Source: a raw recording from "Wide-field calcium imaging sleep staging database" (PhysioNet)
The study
The collection holds GCaMP recordings of 12 mice at 16.81 Hz, scored in 10 s epochs as wake, NREM sleep, REM sleep or artefact, for work on sleep staging from calcium imaging.

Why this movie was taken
It is one recording of many, from mouse Ms10, and may be uneventful. The minute was picked to hold a change of state if there was one; the authors scored all six epochs awake. It is a single view of the whole dorsal cortex in a live mouse, front apparently up; single cells are not resolved. Grey level shows the processed signal of GCaMP, a calcium sensor: mid-grey is baseline, white +4.0%, black -4.0%; outside the brain is black. The whole-brain mean appears to have been removed, so shared slow waves are hidden and regions can look opposed. There are 504 frames over 0 to 60 s, each the mean of 2 (about 0.12 s apart), enlarged 4-fold. Contrast is fixed within this movie but differs between movies. Scale not recorded; no stimulus or treatment, exact genotype or GCaMP version is stated.

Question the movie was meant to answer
How does the calcium signal vary across the dorsal cortex and over time during this minute, and how does it relate to the scored state?

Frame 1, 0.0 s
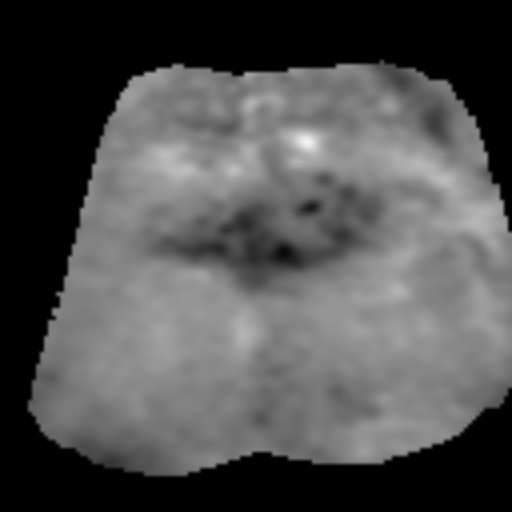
The system is the awake mouse's dorsal cortex: frontal and motor areas at the front, somatosensory areas to the sides, retrosplenial cortex along the rear midline and visual areas behind. When neurons fire, calcium enters through voltage-gated channels and synaptic receptors, and GCaMP brightens as it binds. Each patch therefore pools many cell bodies and much neuropil, smoothed over tenths of a second by the sensor. Long-range, callosal and thalamic connections usually make matching areas of the two hemispheres rise and fall together. In other work, wakefulness brings desynchronised, movement-linked patterns, whereas NREM brings large slow waves. With no stimulus, this minute tests how spontaneous activity is shared among regions while the mouse is scored awake.

At this moment the cortex is regionally divided. A band spanning both hemispheres, probably medial motor and limb somatosensory cortex, sits below the brain-wide average, while patches of frontal cortex just ahead of it lie above, most strongly beside the midline in one hemisphere. Posterior cortex stays near baseline. The roughly bilateral band fits coupled hemispheres, but mean removal means it need not be truly silenced, and its small, sharp dark spots could be vessels or residual blood signal. One frame cannot confirm wakefulness.

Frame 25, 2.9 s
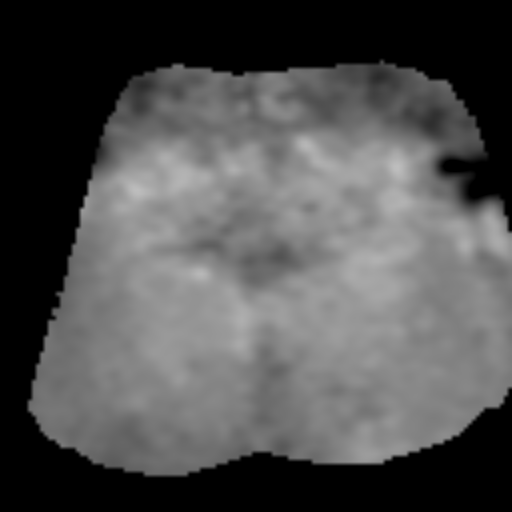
The medial motor and limb somatosensory cortex leaves its below-average state, probably because its neurons are recruited as the mouse begins to move. The medial band creeps up from about -1.9 to -1.3% over 2.3 s, then jumps to near average within about 0.4 s. The cortex flanking it on both sides, probably forelimb motor and somatosensory cortex, rises at the same moment to about 1% above average, while parietal cortex behind hardly moves. A simple shift in the removed mean cannot produce such a regional step. Near-simultaneous recruitment on both sides fits callosally coupled areas sharing motor, thalamic or arousal input. The strong frontal focus beside the midline fades more gradually and the frontal rim falls.

Between 2.6 and 2.9 s, in step with this rise, a sharp-edged, saturated notch appears at the anterolateral margin of one hemisphere. It is too abrupt and deep for cortical calcium; an object crossing the light path, or the brain shifting against the window edge, is likelier. Either would hint at movement and support the wake score, though movement could also distort nearby signal. The rear midline stays slightly low.

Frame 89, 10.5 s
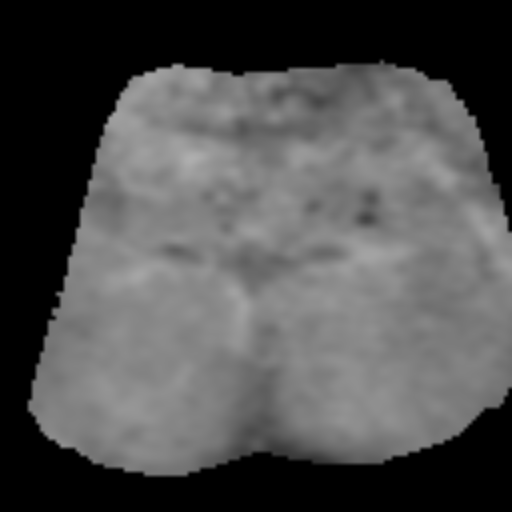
The dorsal cortex settles toward a more even distribution of activity, probably as the suspected movement ends. Posterior parietal and neighbouring visual cortex rise in both hemispheres to a peak of about 1.3% at 3.7 s, then drift back to about 0.3% by 10.5 s. This bilateral rise could reflect shared movement or arousal input. The deep marginal loss also lowers the removed mean, but it covers too little cortex to lift the rest by more than about 0.2%, so most of the rise is not explained that way if the mean is simply subtracted. The loss spreads along the frontal margin, is deepest near 3.7 s, and eases by 6.7 s, but it deepens again at the same frontal edge around 8.7 s before fading by 10.5 s. A slow shift of the brain, or blood, at that edge explains such a return at least as well as an object crossing the light path.

Rear midline cortex, probably retrosplenial, falls further by 5.4 s and stays low. Slow blood-volume change in the large venous sinuses there could produce the same signal. Small fixed spots and paired streaks that sharpen in place also look vascular. Nothing here separates wake from sleep.

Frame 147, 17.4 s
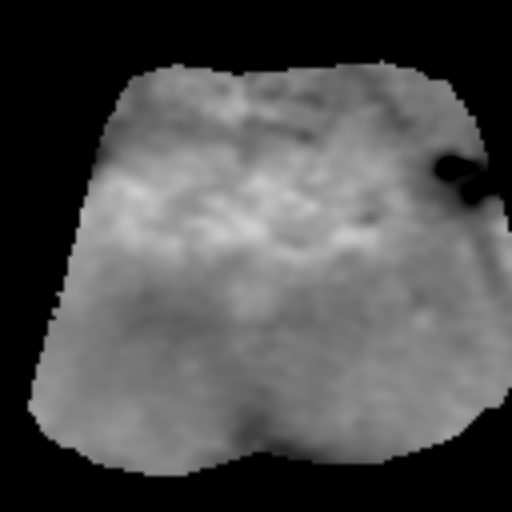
Motor and limb somatosensory cortex is recruited in two brief bilateral bouts, probably as the mouse moves. After a small lateral loss at 11.9 s with no cortical response, the cortex flanking the medial band steps up at 13.1 s on both sides, by about 0.7% in one hemisphere and 0.5% in the other, and parietal cortex dips; this bout fades within about half a second. A stronger one begins at 17.4 s, when the whole band jumps by 0.5 to 0.9% within two samples, about 0.2 s, and parietal cortex falls. Recruitment this quick suits spiking and synaptic input reported by GCaMP better than slow blood-volume change, although brain movement could add to the fine mottling.

Each bout coincides with a deep loss at the same anterolateral margin, to about -2.6% and then saturation. The margin also brightens at 15.1 s and darkens at 16.2 s without a bout. The loss takes the same two-lobed shape in the same place at 11.9, 13.1 and 17.4 s, which favours the brain shifting against a fixed vessel or window edge over a passing whisker or paw. The loss lowers the removed mean only slightly, so the contrast between motor and parietal cortex is regional. The pairing fits movement-linked wakefulness; parietal cortex may be suppressed or merely less recruited.

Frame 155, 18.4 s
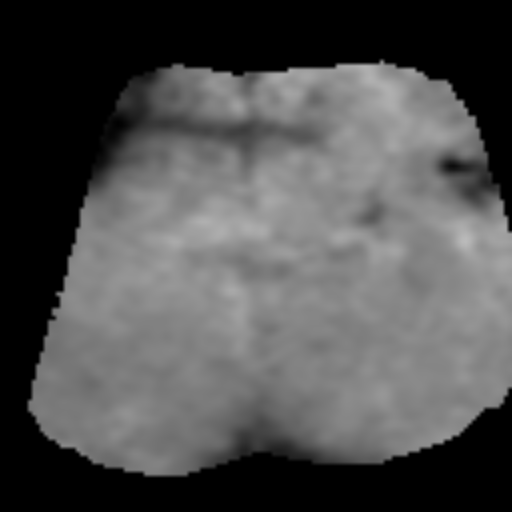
The bilateral recruitment of motor and limb somatosensory cortex is ending, probably because the neurons' movement-related drive falls and calcium is cleared from them. The band stays high until about 18.0 s, loses most of its excess by 18.4 s and is back to average by 18.5 s, while parietal cortex rises from below to above average. Mean removal could exaggerate their opposition, but a simple subtraction cannot erase the contrast between them. The plateau of about 0.7 s and quick joint collapse suggest a brief shared input rather than a travelling wave.

The lateral loss peaks around 17.5 to 17.8 s and shrinks as the band fades, keeping the suspected movement and cortical activity closely paired. The opposite anterolateral margin darkens from about 17.4 s, with the start of the bout, and stays low after it ends. A narrow transverse line across frontal cortex sharpens with a short midline branch. This pattern suggests vessels, through dilation or slight brain displacement, more than neuronal silencing. The episode fits active wakefulness, but does not prove it.

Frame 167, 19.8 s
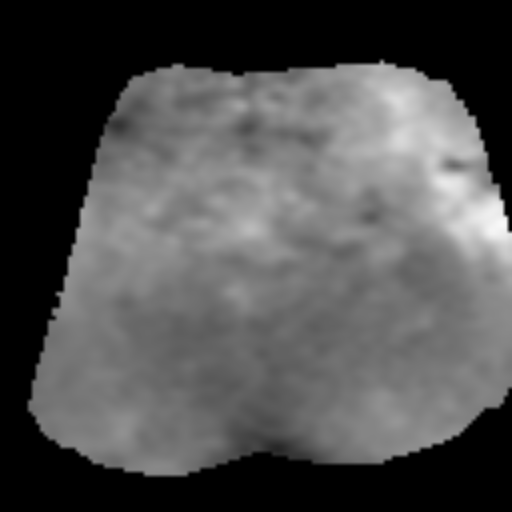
The dorsal cortex swings from a posterior-high to an anterior-high balance, probably as motor and limb drive lapses and returns. Medial motor and limb cortex dips just below average by 18.8 s, then recovers in both hemispheres by 19.8 s, while parietal cortex falls from about 0.5% above average to 0.7% below and retrosplenial cortex follows. The change is bilateral, as expected of coupled hemispheres. The bright flank raises the removed mean by too little to explain a parietal fall of more than 1%.

The anterolateral margin of one hemisphere meanwhile climbs well above average, starting around 18.6 to 18.8 s, reaching frontal cortex by 19.3 s and near saturation locally by 19.8 s. Mouth or face somatosensory cortex and neighbouring motor cortex could be recruited late in the suspected movement, and a climb over about 1 s is compatible with GCaMP. However, the opposite margin only recovers toward average, and this same edge was deeply dark a second earlier, so displacement, reflected light or blood volume is likelier. The transverse lines and fixed spots fade again, consistent with transient vascular change or brain displacement. Wakefulness remains plausible, not proven.

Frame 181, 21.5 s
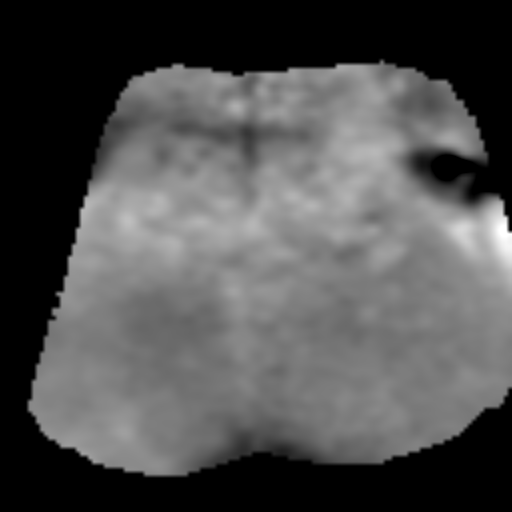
The mouse's motor and limb somatosensory cortex is modestly recruited again in both hemispheres, probably by renewed movement-related drive. The rise is gradual: the cortex flanking the medial band climbs from about 0.3% at 19.8 s to 0.6% by 20.6 s and nearly 1% by 21.5 s, so much of it precedes the deep lateral loss at 21.2 s. That loss lifts the rest through mean removal only slightly. Rear midline cortex, probably retrosplenial, recovers toward average except at its posterior edge, while parietal cortex stays lower on one side, so coupling between the hemispheres is incomplete.

The frontal part of the one-sided bright flank fades by about 20.6 s. Just ahead of its remaining bright edge, a small spot already present at 19.8 s darkens in place, then expands and saturates between 20.9 and 21.2 s. This further weakens the idea of an object crossing the light path: brain displacement against a fixed vessel or window-edge feature is likelier, and could explain some of the bright flank too. The frontal transverse and midline lines sharpen alongside, again suggesting displacement or vascular change. Together these fit movement during wakefulness, without proving it.

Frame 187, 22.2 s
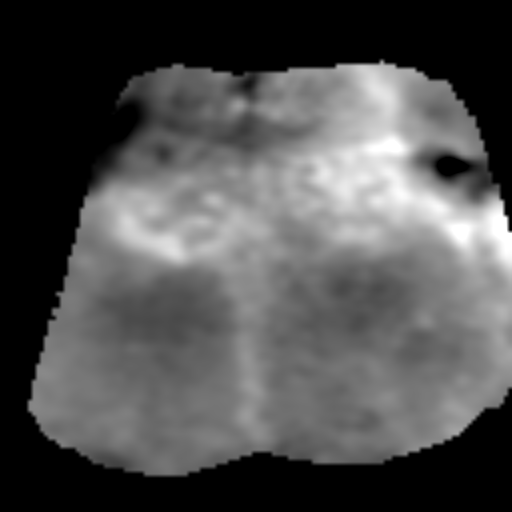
The motor and limb somatosensory cortex is recruited strongly in each hemisphere, but not at the same instant. In the hemisphere opposite the lateral loss, lateral motor-limb cortex steps from about 1.2 to 1.7% at 21.6 s and then holds. On the loss side the matching area stays near 0.8% until 21.9 s, then climbs past 1.6% by 22.2 s and nearly saturates together with frontal cortex ahead of it. The medial core barely changes. A lag of about half a second is long for callosal or shared thalamic drive; successive limb movements could produce it, but so could brain displacement on the later side.

Parietal cortex behind the band falls, at last on both sides, while the retrosplenial midline rises. The bright area raises the removed mean, but too little to create this difference; local inhibition or simply weaker recruitment could.

The lateral loss peaks around 21.7 to 21.8 s and is shrinking as the later surge begins. The opposite anterolateral margin instead darkens to saturation as frontal cortex on the loss side brightens. Opposite changes at the two sides favour brain tilt or shift, so the one-sided surge is weaker evidence of neuronal recruitment than a bilateral bout. Both readings fit movement in wakefulness.

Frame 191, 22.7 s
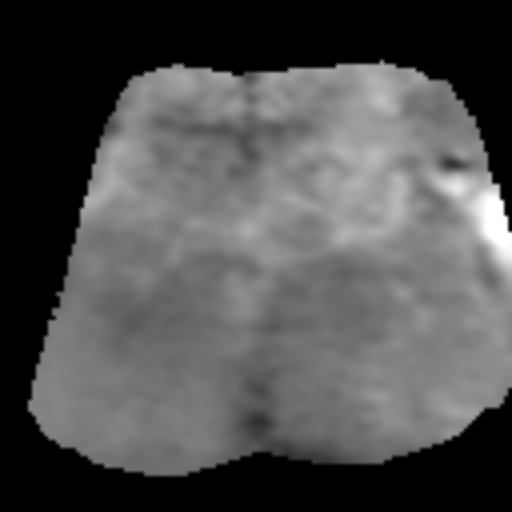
The burst of motor and limb somatosensory recruitment ends in both hemispheres, probably as movement-related drive stops, neurons clear their calcium and the brain settles. In the hemisphere opposite the lateral loss the activity holds until 22.3 s and halves within a single sample, about 0.1 s, by 22.4 s. On the loss side it halves only between 22.5 and 22.7 s, leaving about 1% there while the other side is close to average. Parietal cortex returns only part of the way toward average. Mean removal contributes to that, but cannot erase the contrast between areas. A halving in 0.1 s is quicker than fast sensors normally allow; for jGCaMP7f the half-decay of population responses is nearly 0.3 s (PMC10060165). Brain displacement therefore probably shaped part of the burst.

The rear midline, probably retrosplenial, reverses from slightly high to focally low by 22.7 s. The fading band should have lifted it through the mean, and slow blood-volume change is too sluggish, so displacement of the venous sinus or a real drop in activity is likelier here. The lateral loss shrinks and the opposite margin recovers, but a saturated bright rim persists at the edge, favouring displacement over calcium there.

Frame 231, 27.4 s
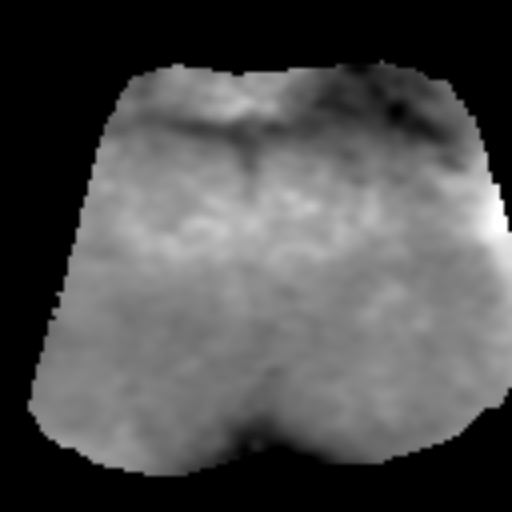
The motor and limb somatosensory cortex of both hemispheres is recruited again, this time for longer, probably by continuing movement-related drive. Its activity is nearly even with its surroundings by 24.2 s, then the band stands clearly above average by 25.9 s and remains so at 27.4 s. This persistence suits ongoing spiking better than a single jolt of the brain, and suggests repeated bouts of movement in an awake mouse. Parietal cortex is low at 25.9 s but near average by 27.4 s; the falling removed mean may help lift it.

Lateral frontal cortex in one hemisphere darkens beside a bright flank that grows until about 25.9 s. As the flank shrinks, the darkness shifts forward and deepens by 27.4 s, suggesting displacement or blood more than neuronal silencing. The rear midline darkens gradually from 24.2 s and saturates, while the frontal transverse line and its midline branch sharpen together. This slower course strengthens a venous blood-volume explanation, perhaps following the earlier burst.

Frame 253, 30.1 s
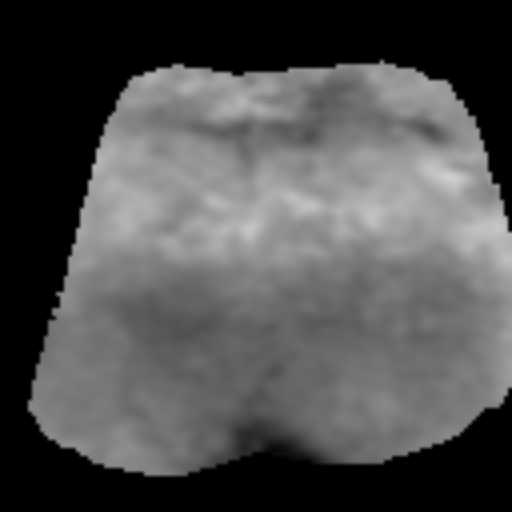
Motor and limb somatosensory cortex stays recruited in both hemispheres, probably because movement-related drive continues, and the activity now spreads sideways into lateral somatosensory cortex. The medial band is nearly steady throughout, while the cortex flanking it lightens from about 28.7 s to form a broader belt by 30.1 s. Several seconds of sustained signal favours ongoing spiking over a brief jolt of the brain.

Parietal cortex falls on both sides from about 28.7 s, more deeply in one hemisphere. Frontal recovery raises the removed mean and may contribute, but the growing contrast with the band must be regional: weaker recruitment or local inhibition.

The one-sided frontal loss lifts mostly between 28.3 and 29.2 s as the lateral bright flank shrinks, so the two again look linked, by settling displacement or blood rather than neurons. The frontal transverse line fades and then re-sharpens while the rear midline stays dark, which weakens my earlier suggestion that one venous change explains both. The pattern remains compatible with active wakefulness.

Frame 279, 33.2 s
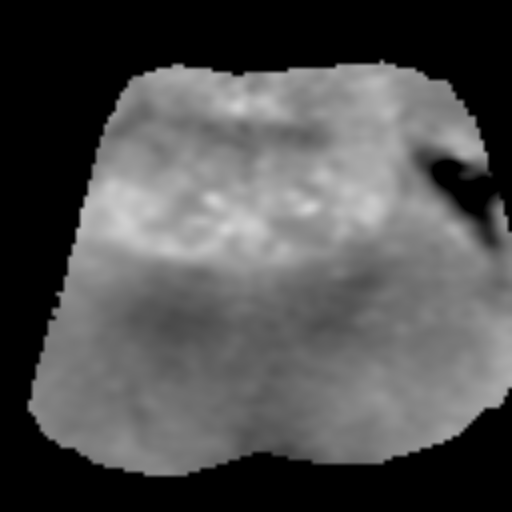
Motor and limb somatosensory cortex ends its sustained recruitment and is then recruited afresh in both hemispheres, probably because movement-related drive pauses and returns. The band stays high until 30.5 s, fades by 31.1 s, lightens slightly by 32.1 s and stands strongly above average at 32.7 and 33.2 s. Opposite the lateral loss it reaches far sideways, perhaps into forelimb or face somatosensory cortex; the other side may be masked. Parietal cortex falls as the band returns, visibly on one side by 32.1 s and on both by 32.7 s. The deep loss should lift it through the mean, so lower relative activity there is regional.

A faint lateral spot persists from 30.5 s, then deepens into two spots that merge by 33.2 s, again favouring displacement against fixed features, though a crossing object remains possible. The rear midline recovers mainly after 32.7 s, rather abruptly for slow venous refilling alone. A renewed movement bout fits wakefulness.

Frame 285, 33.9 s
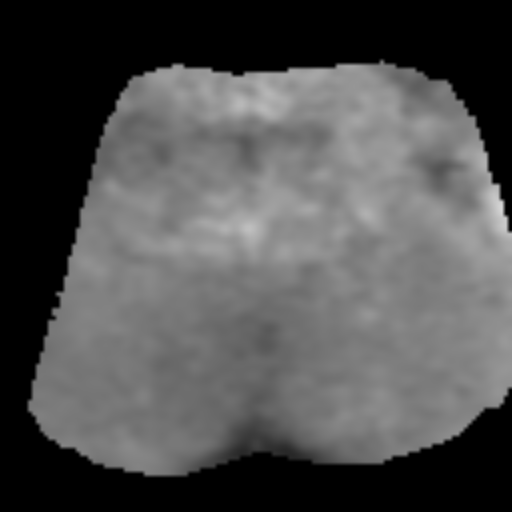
The renewed bout of motor and limb somatosensory recruitment ends in both hemispheres, probably because movement-related drive stops and calcium is cleared. The band holds until 33.3 s, then fades mostly by 33.6 s. Its lateral extension, opposite the dark loss, disappears, while a weak medial excess remains. Parietal cortex returns to near average in parallel, so the front-to-back contrast collapses as one pattern, as it did at 18.4 s. Losing half to two thirds of the lateral excess in about 0.3 s is quick, but a fast GCaMP has a half-decay of that order (PMC10060165), so calcium clearance could explain it; displacement may add but is not required.

The lateral loss clears later, mainly after 33.5 s, so its disappearance cannot have started the band's fall by raising the mean. It shrinks back into two spots in place, which fits brain tissue relaxing against fixed features better than a crossing object. The rear midline darkens again from about 33.4 s, undoing its recovery within a second. As at 22.7 s, this accompanies the end of a bout and favours displacement or a real retrosplenial drop over slow venous filling. Repeated brief bouts still fit wakefulness.

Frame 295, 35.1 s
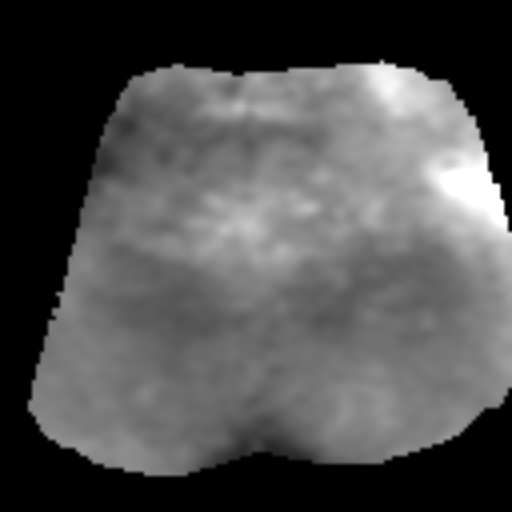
Medial motor and limb somatosensory cortex keeps a modest excess in both hemispheres, probably because movement-related drive never fully stopped, while parietal cortex behind it falls again. The band holds, then strengthens slightly from about 34.7 s. Parietal cortex sinks from about 34.5 s and is clearly low on both sides by 35.1 s. The bright flank raises the removed mean, which should lower the band too, so the growing contrast is regional, from weaker parietal recruitment or inhibition. Along the midline, cortex ahead of the dark posterior edge, probably retrosplenial, recovers toward average.

The flank that held the two dark spots reverses: they vanish by 34.1 s, and the same place brightens to saturation by 34.7 s and stays there. Meanwhile the opposite anterolateral margin darkens. Opposite changes at the two edges favour the brain shifting or tilting sideways, past its resting position. Recruitment of mouth or face cortex could add to the brightening, but one-sidedness makes it a weaker sole explanation. Movement in wakefulness still fits.

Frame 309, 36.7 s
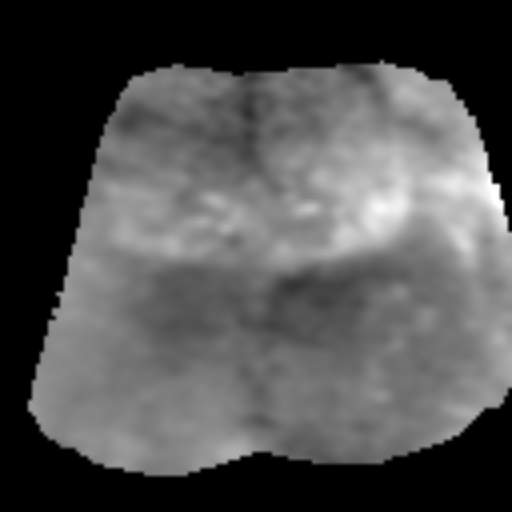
Motor and limb somatosensory cortex is recruited again in both hemispheres, probably by renewed movement-related drive on top of the modest excess that persisted, and the activity then moves sideways. The medial core is steady until 35.7 s and peaks near 1.6% at 36.0 s, then falls back to about 0.4% by 36.7 s while the lateral parts grow. One hemisphere gains an intense lateral focus of nearly 2% by 36.5 s, perhaps forelimb somatosensory cortex, against about 0.8% on the other side, so drive may be stronger to one limb, although displacement could add to it. Parietal cortex sinks behind a sharp border, deepest near the midline on the focus side by 36.7 s.

The bright lateral flank collapses between 35.7 and 35.9 s, just as the bout starts and too fast for calcium clearance, then brightens again by 36.5 s; a brief dark spot marks the gap. This weakens the face-cortex explanation and favours displacement. The rear midline climbs from about -2.7% to near average after 35.9 s, continuing even as the medial core fades, so it tracks displacement or retrosplenial activity rather than the band itself. The frontal transverse line fades while the midline one sharpens, so they need not share one cause. Active wakefulness still fits.

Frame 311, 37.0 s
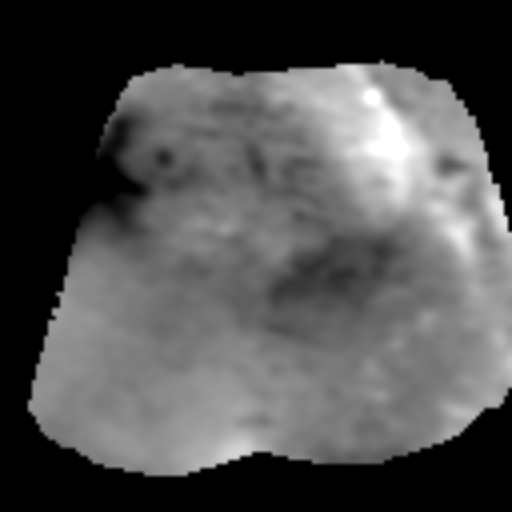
The motor and limb somatosensory cortex of both hemispheres loses its remaining excess, perhaps because movement-related drive drops, but probably also because the brain shifts abruptly. The band and its intense lateral focus are already much weaker by 36.9 s, and by 37.0 s the lateral part on the dark-margin side lies well below average. Calcium clearance alone should not take so little time, so this weakens my earlier reading of that focus as mainly forelimb recruitment.

Lateral frontal cortex ahead of the focus brightens by 36.9 s and saturates by 37.0 s, while the opposite anterolateral margin darkens to saturation in step. Motor cortex could be recruited on the bright side, but such sharp, opposite changes favour sideways tilt or displacement. The rear midline jumps in the same frames to about 1% above average, although the band is collapsing, so it belongs with the shift more than with motor recruitment. Small dark spots appear on both sides as the frontal midline line breaks up, which also fits shifting vessels.

Parietal cortex recovers toward average on the dark-margin side but stays low on the other. A simple subtraction of the mean acts on both equally, so this asymmetry is probably in the signal, though not necessarily neuronal. Vigorous movement in wakefulness still fits.

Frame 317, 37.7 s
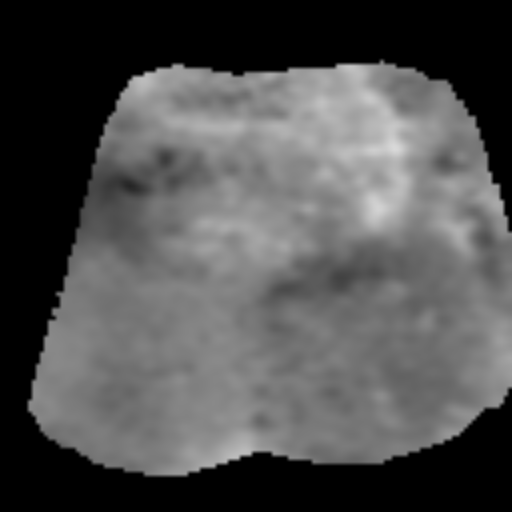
The dorsal cortex relaxes toward a more even pattern, probably because the brain settles back after the abrupt shift and movement-related drive weakens. The bright lateral frontal cortex stays saturated until 37.1 s, then fades steadily to a modest excess by 37.7 s. The opposite dark margin clears over the same period, leaving small spots in place. This joint return favours recoil from sideways displacement. However, the fade is slower than the onset, as GCaMP's decay typically is, so some one-sided motor or forelimb recruitment may be mixed in. A surviving narrow rim and transverse streak look more like vessel edges than cortical areas.

Medial motor and limb cortex keeps a weak excess in both hemispheres. Parietal cortex stays low only on the bright-flank side and partly recovers, while posterior cortex in the other hemisphere slips slightly toward average. Mean removal cannot drive these opposite changes, so the hemispheres themselves are converging. A movement bout ending in wakefulness still fits.

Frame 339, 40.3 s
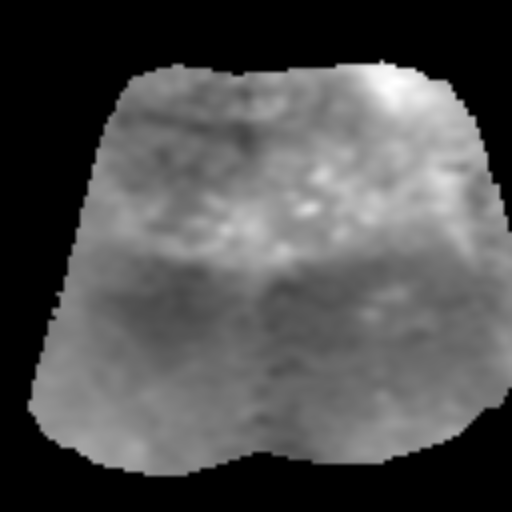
The medial motor and limb somatosensory cortex is recruited again in both hemispheres, so the previous lull was only a brief pause, probably in movement-related drive. The medial band regains most of its strength by 38.2 s, from about 0.6 to 1.1%, edges up to 1.3% by 39.5 s while the remaining frontal flank and the opposite dark margin fade, then stays high through 40.3 s. The recovery is strongest near the midline and on the bright-flank side; lateral limb cortex opposite only returns to average. This sustained course suits spiking and synaptic input better than another abrupt shift, although the fixed bright spots within the band may be vessel edges.

Parietal cortex in the previously higher hemisphere starts sinking around 38 s and falls fastest after 39.5 s; by 40.3 s both sides are low. Its slower course suggests that parietal activity is not simply a mirror of the band; inhibition or withdrawal of input is possible, but frontal brightening also raises the removed mean.

That frontal edge brightens on one side only, saturating by 40.3 s, while frontal cortex opposite darkens and its transverse line re-sharpens. Renewed tilt or blood change is likelier there than recruitment. The rear midline darkens over about 2 s, compatible with venous filling. Wakefulness still fits.

